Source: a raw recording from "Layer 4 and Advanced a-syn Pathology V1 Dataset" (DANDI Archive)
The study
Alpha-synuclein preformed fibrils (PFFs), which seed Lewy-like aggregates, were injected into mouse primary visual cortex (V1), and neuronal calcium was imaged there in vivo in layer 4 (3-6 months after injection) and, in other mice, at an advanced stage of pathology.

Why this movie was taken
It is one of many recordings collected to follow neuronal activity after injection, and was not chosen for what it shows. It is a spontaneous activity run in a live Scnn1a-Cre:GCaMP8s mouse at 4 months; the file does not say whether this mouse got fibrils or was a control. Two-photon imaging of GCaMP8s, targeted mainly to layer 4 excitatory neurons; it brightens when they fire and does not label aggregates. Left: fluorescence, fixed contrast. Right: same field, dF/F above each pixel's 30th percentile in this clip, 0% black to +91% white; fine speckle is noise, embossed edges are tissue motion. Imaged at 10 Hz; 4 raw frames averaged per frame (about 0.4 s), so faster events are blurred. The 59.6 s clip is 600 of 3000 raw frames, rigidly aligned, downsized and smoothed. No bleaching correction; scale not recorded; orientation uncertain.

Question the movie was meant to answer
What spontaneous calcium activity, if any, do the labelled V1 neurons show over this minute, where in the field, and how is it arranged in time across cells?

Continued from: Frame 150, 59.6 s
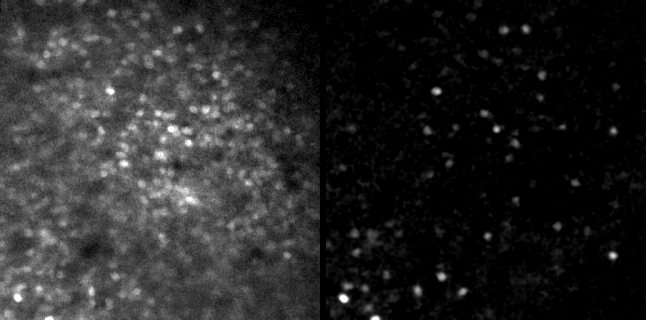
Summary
Layer 4 excitatory neurons receive thalamic and cortical input and excite one another; firing admits calcium that GCaMP8s reports. Over this minute a scattered minority of labelled cells was active at any moment, in and outside the dense population. Activity passed between cells with staggered starts and decays. The main signal of a typical cell lasted about 2.4 s at half height (middle half of cells 1.6–3.6 s), and one small soma held for about 10 s, which suggests repeated firing.

After a low at about 6.4 s, when only about six cells were clearly active, broader, loosely grouped episodes rose: about 14–15 s, 19–20 s, 28–29 s, 32–33 s and a long one from about 37 to 46 s. Up to about 40 cells were active together, recruited over a second or more. The first four thinned within seconds; the last kept about 30–40 cells active by changing members. Partly shared drive is plausible, but was not measured. From about 50 s, activity shifted mainly to outlying cells.

The episodes reuse cells. Nearly all the cells active at 25.2 s return at 32.8 s, and about half of those active near 19.6 s return near 38 s, both far above chance. The final active set shares fewer cells with the first. Slow focus drift could contribute to these returns, but roughly half of the resting somata stayed steady in contrast, within about a tenth, so drift alone is a poor explanation of strong somatic rises.

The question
The movie answers this partly. It clearly shows spontaneous somatic calcium activity: sparse, spread across the field, and mostly staggered, with no field-wide volley. The round, strong somata at 25.2, 32.8 and 42.8 s show where. The sequences at 31.2–33.2 s and 37.6–40.0 s show cells joining and leaving a broader episode at different times. The number of co-active cells varies more than when each cell's trace is shifted in time independently, so there is some coordination beyond chance.

It does not establish what coordinates them. Shared brightness changes and possible focus drift affect faint signals, 0.4 s averaging hides fast order, and the percentile baseline can hide steadily active cells. Spikes, arousal and alpha-synuclein effects are also unresolved.

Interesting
1. Similar groups of cells return: 25.2, 32.8 and 42.8 s share most members, and 19.6 and 38 s share a far-side group; 0.0 and 59.6 s overlap less. This could be switching between network states, local assemblies or a returning focal plane. I am confident of the first two recurrences, but not of their cause. Compare frames with a z-stack, and test recurrence across all 3000 frames after drift correction.

2. Adjacent somata often peak and fade separately, as in the edge pair at 25.2–28.4 s. They may receive different inputs or integrate them differently; across the field, nearby cells were no more correlated than distant ones. I am fairly confident of the offsets, but not of the mechanism. Correlate neuropil-corrected raw traces with distance against time-shifted controls, then stimulate single cells.

3. Some neurons hold calcium for seconds, such as the small soma at 40–50 s. This could be sustained firing or slowed calcium clearance. Spontaneous clips from two other mice and another from this mouse show similarly long signals, so they are not peculiar to this recording. I am moderately confident that it is firing. Test with cell-attached recording during imaging, then compare PFF and control mice.

